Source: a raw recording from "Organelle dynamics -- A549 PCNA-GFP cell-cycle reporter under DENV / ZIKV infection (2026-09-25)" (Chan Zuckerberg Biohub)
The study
Live A549 human lung adenocarcinoma cells, endogenously tagged with PCNA-GFP, were left uninfected or infected with Dengue or Zika virus at MOI 5 (70,000 cells seeded per well) and imaged in 3D on the mantis label-free and light-sheet microscope. PCNA-GFP is a cell-cycle reporter that marks DNA replication foci in S phase.

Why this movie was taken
It is one of 33 fields of the uninfected control, well C2, the comparison for the Dengue (C3) and Zika (C4) wells. It was not selected for what it shows and may be uneventful. Left panel: PCNA fluorescence in white. Right panel: label-free phase of the same field, one plane. 91 frames, 30 min apart, from 3 h to 48 h after the other wells were infected; 0.227 µm per pixel. The fluorescence is a projection that may not span the cells' full depth, reduced in size and shown with gamma 0.55 and fixed contrast; the brightest parts can saturate. Bleaching, drift and focus are not corrected. Fields of one well can overlap, so they are not independent replicates. No channel reports infection, and the machine-predicted nucleus and membrane channels are not shown.

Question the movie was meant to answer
How do PCNA signal and cell behaviour change over time in uninfected cells, as a reference for the infected wells?

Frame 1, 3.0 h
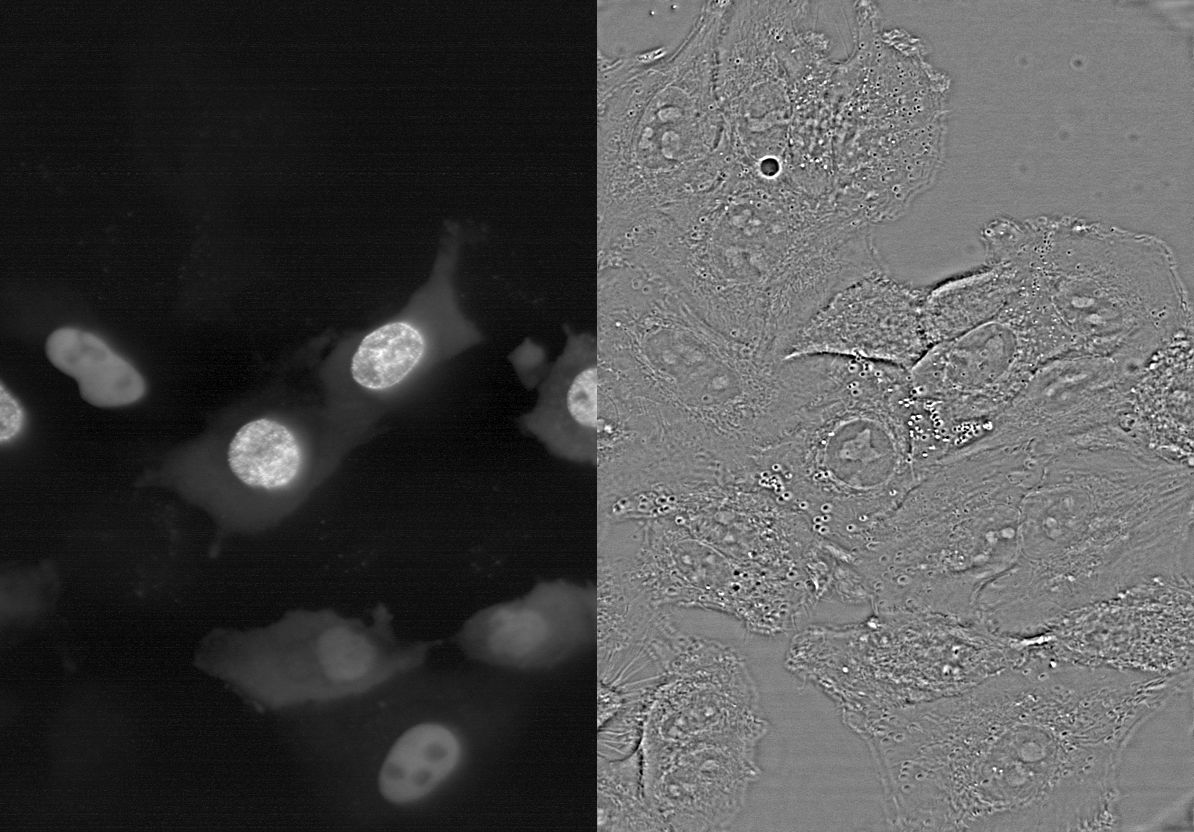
These A549 cells form a loose epithelial sheet with open gaps, and each can move and divide while its endogenous PCNA-GFP reports where it is in the cell cycle. PCNA is the sliding clamp that encircles DNA and tethers polymerases. From other work, it is diffuse in G1 and G2 nuclei, gathers into replication foci in S phase, and spreads through the cell when the nuclear envelope breaks down at mitosis. Without virus, this field sets the baseline of cycling, movement and death against which the Dengue and Zika wells can be judged.

The cells are cycling out of step. Two neighbouring central nuclei are replicating DNA, with PCNA loaded in dense granular foci; the upper one also has a bright rim, which suggests mid S phase, when peripheral chromatin is often copied. The nuclei cut by the side edges look similarly textured. The notched and lowest nuclei hold smooth PCNA that spares the nucleoli, fitting G1 or G2, which one frame cannot separate. Two lower cells with weak nuclear and appreciable cytoplasmic PCNA nearly touch through thin tips and may be recent daughters in G1. Many other cells have clear nuclei and nucleoli in phase but almost no PCNA signal, so they are probably untagged, low-expressing or out of cycle. No cell is visibly in mitosis.

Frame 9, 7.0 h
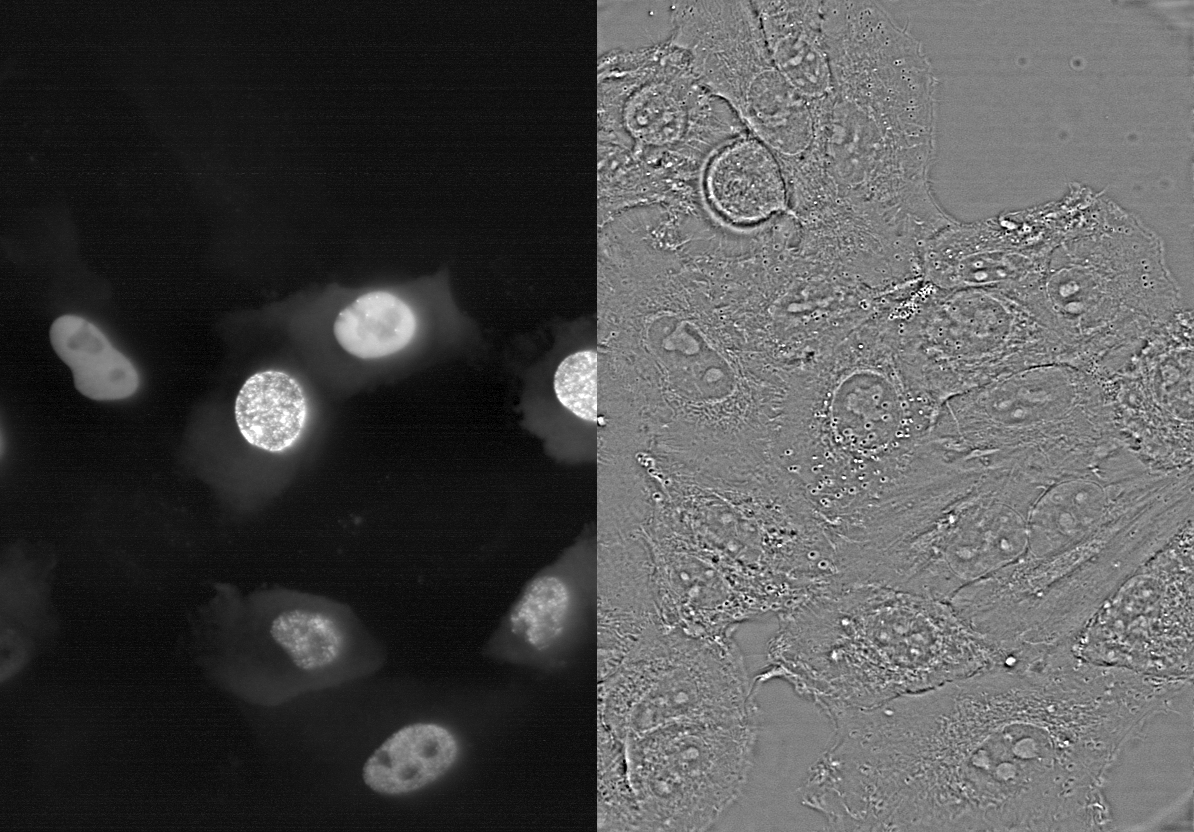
These cells move through S phase on separate clocks, and the interval catches both its start and its end. The upper central nucleus finishes replication: its rim and interior foci coarsen by 5.5 h, dwindle to a few large spots by 6.5 h, and give way to almost smooth PCNA by 7 h. That fits clamps unloading after late-replicating heterochromatin is copied, as the cell enters G2. Its lower neighbour lags, now showing dense foci and a bright rim typical of mid S.

The two lower cells gain nuclear PCNA relative to cytoplasm, then both form foci between 6 and 6.5 h. This near-synchronous S entry supports their being G1 sisters. The lowest nucleus is still smooth at 3.5 h and holds foci by 4 h, so its earlier smooth state was probably G1. The notched nucleus stays smooth and unresolved.

Two PCNA-dim cells at upper left enter mitosis in turn. One, cut by the edge, is round with a plate-like band at 6 h and has split into two bodies by 6.5 h; its neighbour rounds up sharply at 7 h, probably for mitosis too.

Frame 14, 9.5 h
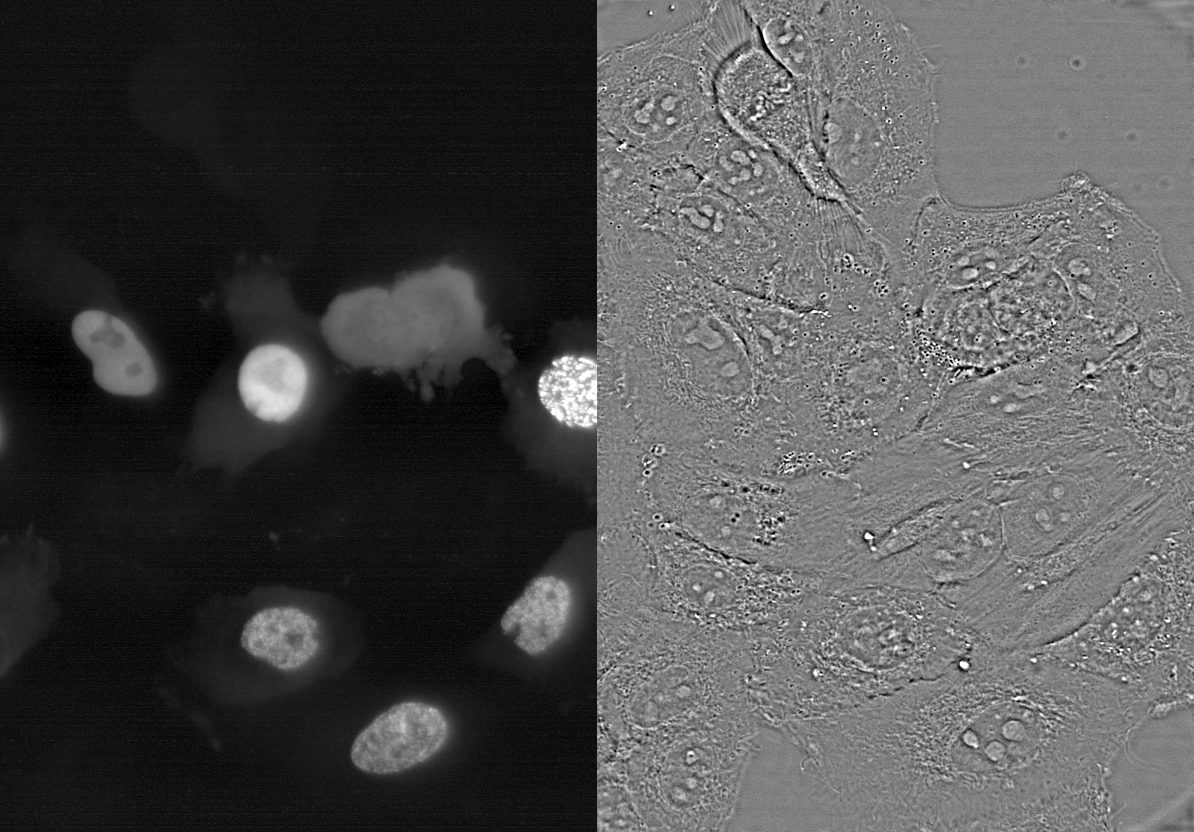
The upper central cell crosses the whole route from G2 through mitosis, confirming that its loss of foci marked the end of S. Its last spots fade by 7.5 h. By 8.5 h the cell is round and PCNA fills it evenly, because nuclear envelope breakdown has released the clamp; a faint darker band through its middle is probably condensed chromosomes excluding it. Two blebbing daughters are present by 9 h and are respreading at 9.5 h, with PCNA only weakly concentrated in the new nuclei, so import is probably just resuming. G2 was brief, about 1 h.

The lower neighbour follows: its foci merge into large late-S clusters by 8.5 h, shrink to a few spots at 9 h and vanish by 9.5 h, so it is now in G2. The nucleus at the right edge is coarsening toward late S, while the lower sisters and lowest nucleus remain in S. The notched one has not entered.

The rounded PCNA-dim cell did divide, leaving two flattened daughters by 8 h. Another nearby retracts at 9.5 h on taut fibres; its nuclear outline is gone and a bright, dense cluster like condensed chromosomes lies inside, so it is probably in mitosis without having fully rounded.

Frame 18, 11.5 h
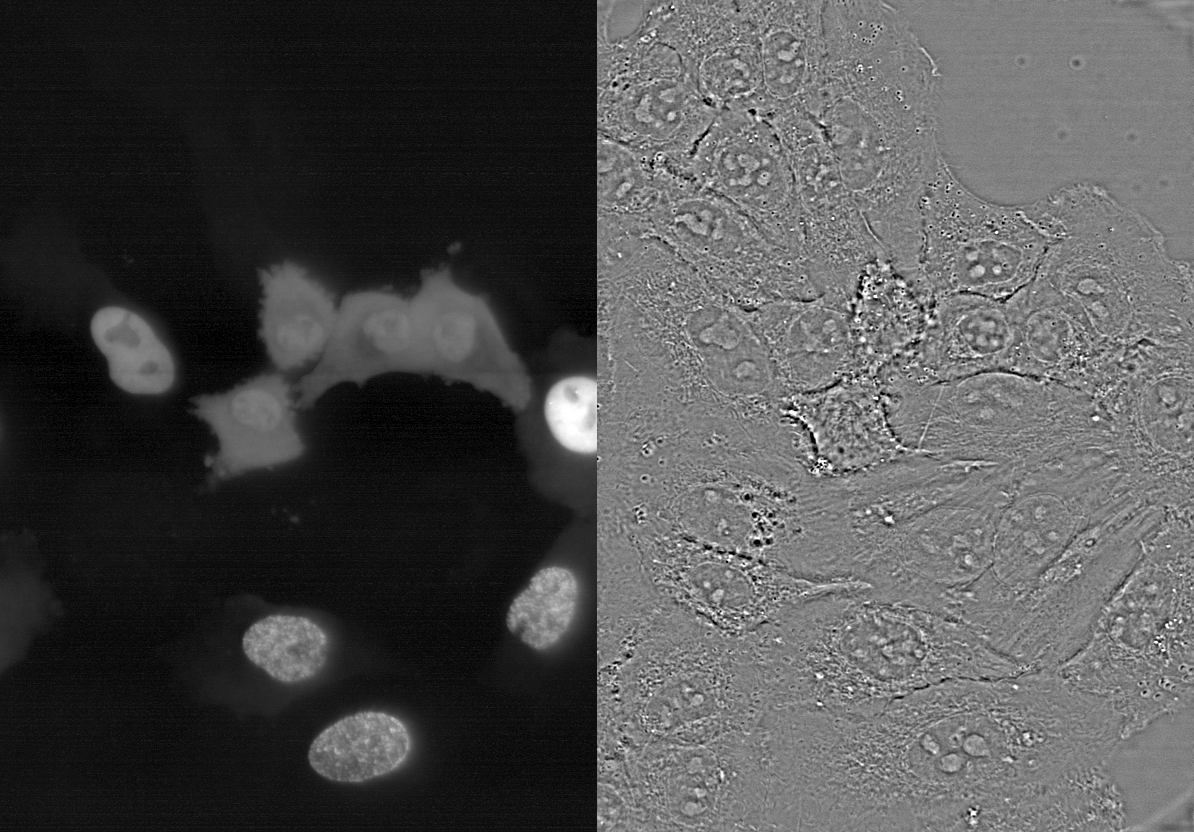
The lower central cell finishes G2 and divides, repeating the route its upper neighbour took. Its nucleolar shadows fade from the PCNA signal by 10.5 h while the nucleus is still intact, probably as nucleoli disassemble in prophase. By 11 h it is already two round, touching daughters filled with PCNA, so envelope breakdown, chromosome segregation and cleavage fit within about 30 min. At 11.5 h the daughters are spreading with spiky edges, and small nuclei faintly enriched in PCNA mark re-formed envelopes.

The older daughters are flatter, but their nuclear enrichment remains modest after 2.5 h, consistent with early G1.

The right-edge nucleus ends S: large clusters at 10.5 h give way to nearly smooth PCNA by 11 h, although saturation could hide residual foci. The lower sisters and lowest nucleus keep replicating, and the notched nucleus stays smooth.

The PCNA-dim cell that retracted has divided. At 10 h its territory is flat again but holds no clear nucleus, and by 10.5 h two small nuclei with fresh nucleoli lie where one large nucleus had been. It therefore segregated its chromosomes while still anchored and only partly rounded.

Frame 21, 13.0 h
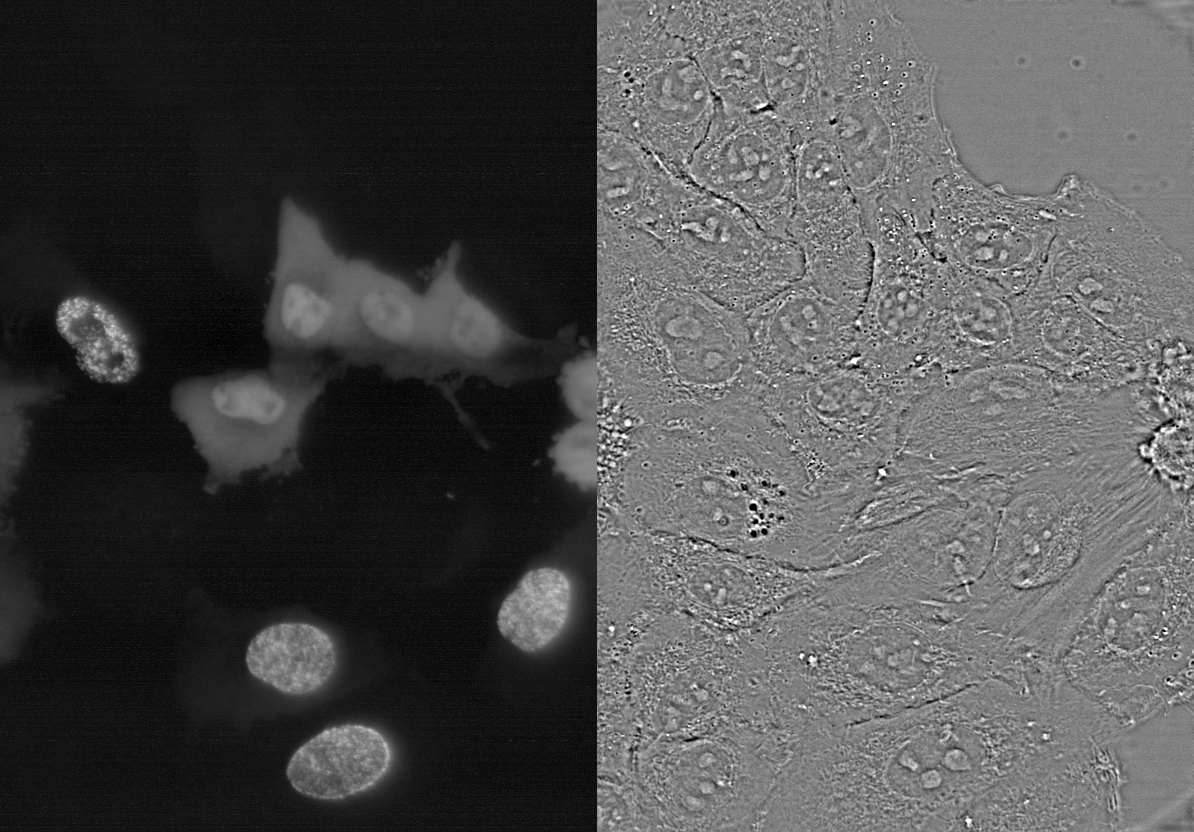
The notched cell finally enters S phase: its PCNA is smooth at 12 h, then breaks into bright foci by 12.5 h that crowd the nuclear edge and surround the dark nucleoli by 13 h. After at least 9 h without foci, and with the other G2 phases lasting only an hour or so, its smooth state was most likely G1. A repair response could also load PCNA, so later progression must confirm replication.

The right-edge cell completes G2 and mitosis. Its nuclear PCNA spreads through a rounded cell by 12.5 h, and two blebbing daughters are present at 13 h, so S exit to division took about 2 h.

The newest central daughters flatten, their nucleoli reappear, and their nuclei concentrate PCNA more strongly than those of the older pair. Nuclear recovery therefore does not simply track time since mitosis; PCNA level or import may differ.

The lower sisters keep replicating, while the lowest nucleus gains a brighter rim, consistent with mid S about 9 h after foci formed.

In a PCNA-dim cell at left centre, small dark vesicles present since the start have swollen beside the nucleus by 13 h, probably fluid-filled compartments.

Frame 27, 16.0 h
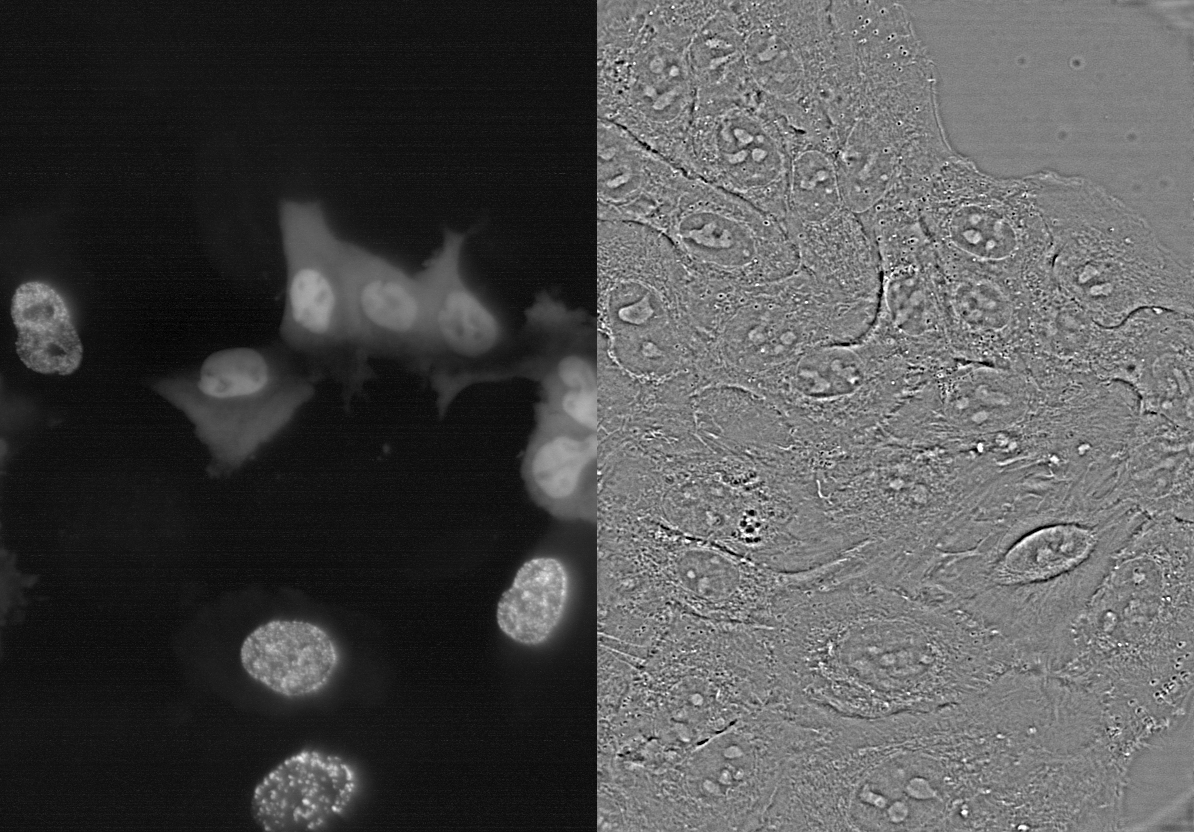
The lowest nucleus moves from mid to late S phase, about 11.5 to 12 h after its first foci formed. Its fine PCNA foci and bright rim persist through 14 h, then resolve by 15.5 to 16 h into large, separate clusters, probably blocks of late-replicating heterochromatin. The lower sisters coarsen only slightly and remain in S after roughly 10 h, so they may be close behind.

The notched nucleus keeps foci for 3.5 h after they appeared, favouring replication over a brief repair response. Its foci look less discrete at 16 h, but it has not reached the large-cluster stage.

The right-edge daughters respread quickly: nuclei re-form by 13.5 to 14 h, and PCNA concentrates in them by 16 h as import resumes. The older central daughters still show no foci 7 h after division, consistent with G1.

Two neighbouring PCNA-dim cells narrow around their nuclei into sharply outlined spindles, the first at 14.5 h and the second by 15.5 h. Their nucleoli are still visible in these frames, so neither has shown itself in mitosis; contraction, crawling over neighbours or approach to mitosis are all plausible.

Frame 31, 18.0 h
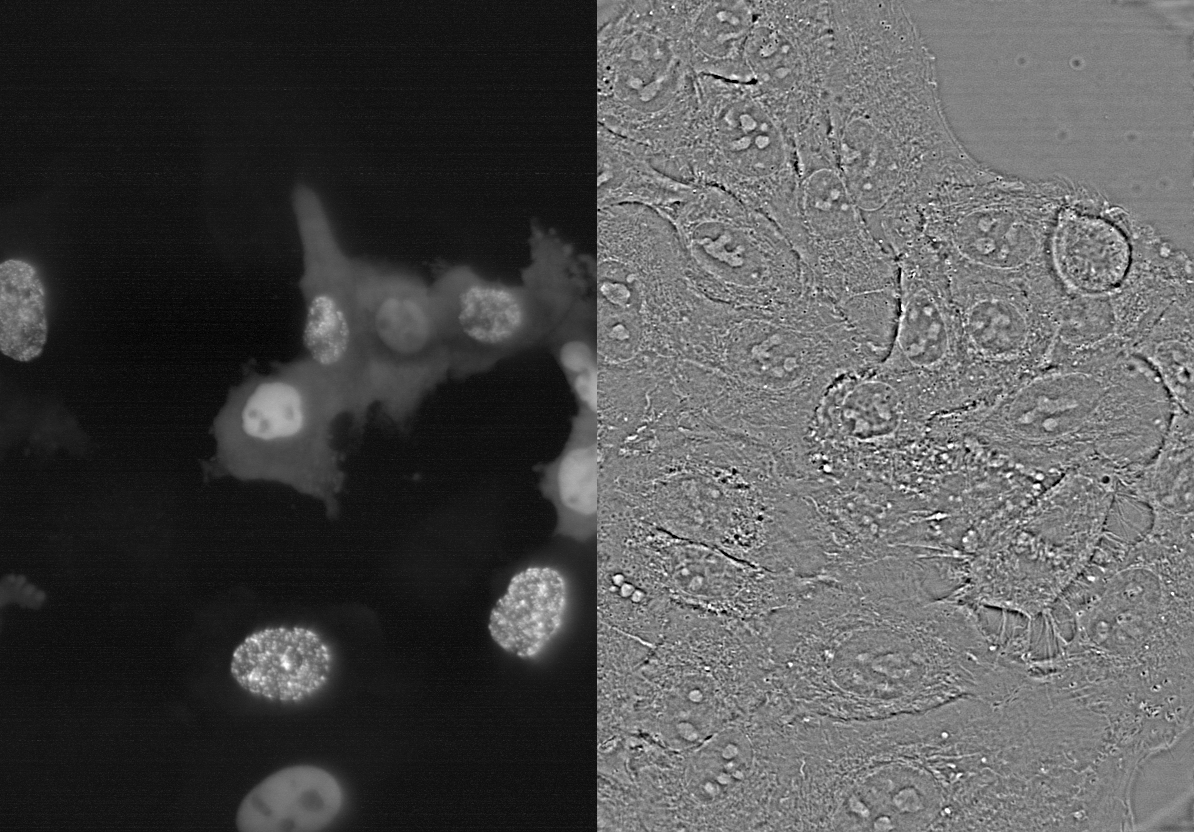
Two of the four central daughters now enter S phase, so the movie captures new cycles beginning from known divisions. The one nearest the right-edge pair, from the older division, forms PCNA foci by 17 h; the upper-left one, from the newer division, follows by 17.5 h, as clamps load onto newly fired forks. Their G1 therefore lasted about 8 and 6.5 h. The other two stay smooth, so one sister from each pair has started first, unlike the near-synchronous lower sisters. The lower-left daughter gains nuclear PCNA relative to cytoplasm, perhaps approaching S, although its more compact shape could contribute.

The lowest nucleus loses its large clusters between 16 and 16.5 h, giving an S phase of about 12 h; it remains in apparent G2 at 18 h. The lower sisters still replicate.

A PCNA-dim cell at the free edge retracts and rounds by 18 h, probably for mitosis. The two spindle-shaped cells also look mitotic. The first holds a bright chromosome-like cluster at 16.5 h and only granular cytoplasm by 17 h. The second loses its nucleoli at 17.5 h, and at 18 h is a retracted polygon on taut fibres with a bright central band, probably a metaphase plate formed without full rounding.

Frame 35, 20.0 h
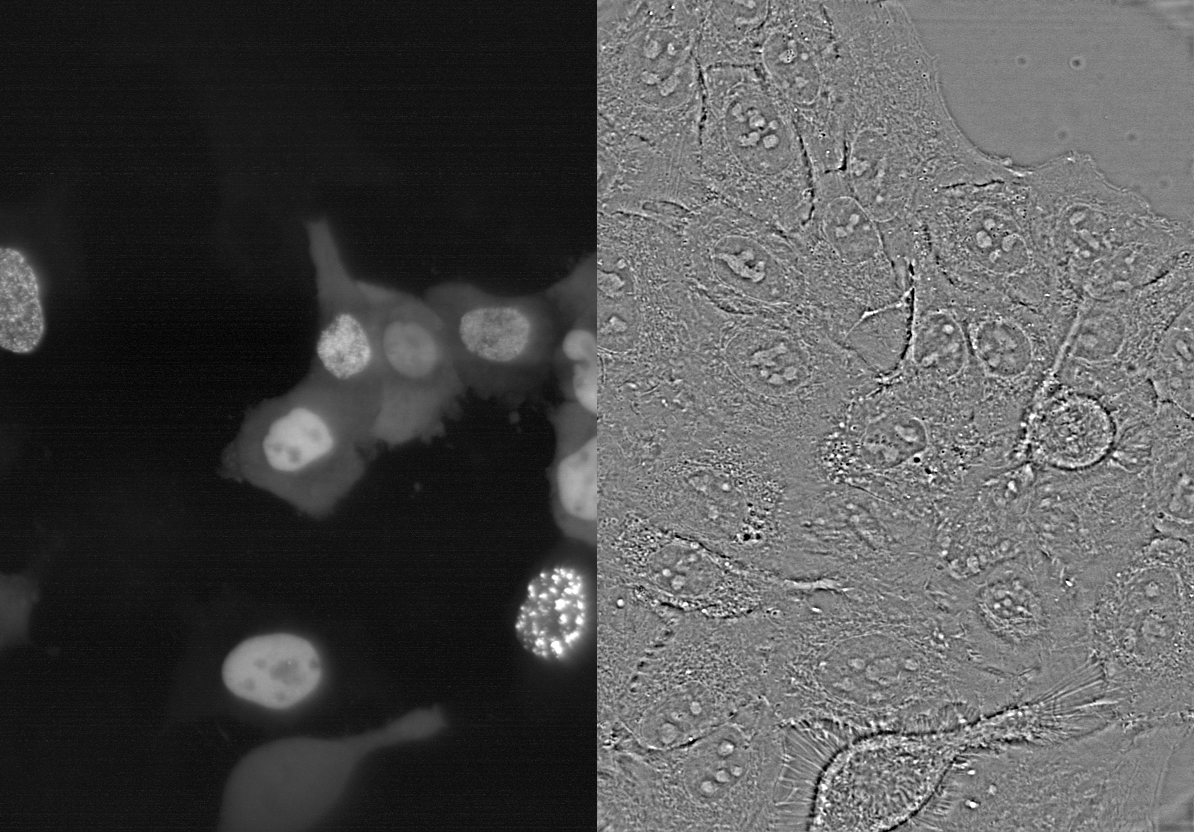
The two lower sisters, which entered S phase together, are now finishing it apart. The left sister's foci coarsen by 19 h, shrink to a few mainly peripheral spots by 19.5 h and are gone by 20 h, as clamps unload after the last heterochromatin is copied. Its S phase lasted about 14 h. Its sister still holds large late-S clusters, so small differences in replication pace have built up.

The lowest cell is entering mitosis after about 3.5 h in apparent G2, much longer than the central cells. Its intact nucleus is visible at 19.5 h; by 20 h PCNA fills the cell, indicating envelope breakdown, while the cell retracts into a teardrop still anchored by taut fibres.

The rounded PCNA-dim cell appears to divide by 18.5 h and its daughters respread. Another retracts by 19.5 h and rounds by 20 h, probably for mitosis.

The two replicating central daughters keep their foci. The lower-left one still lacks clear foci, but its nucleus enlarges and stays PCNA-rich, so compaction alone is a weaker explanation.

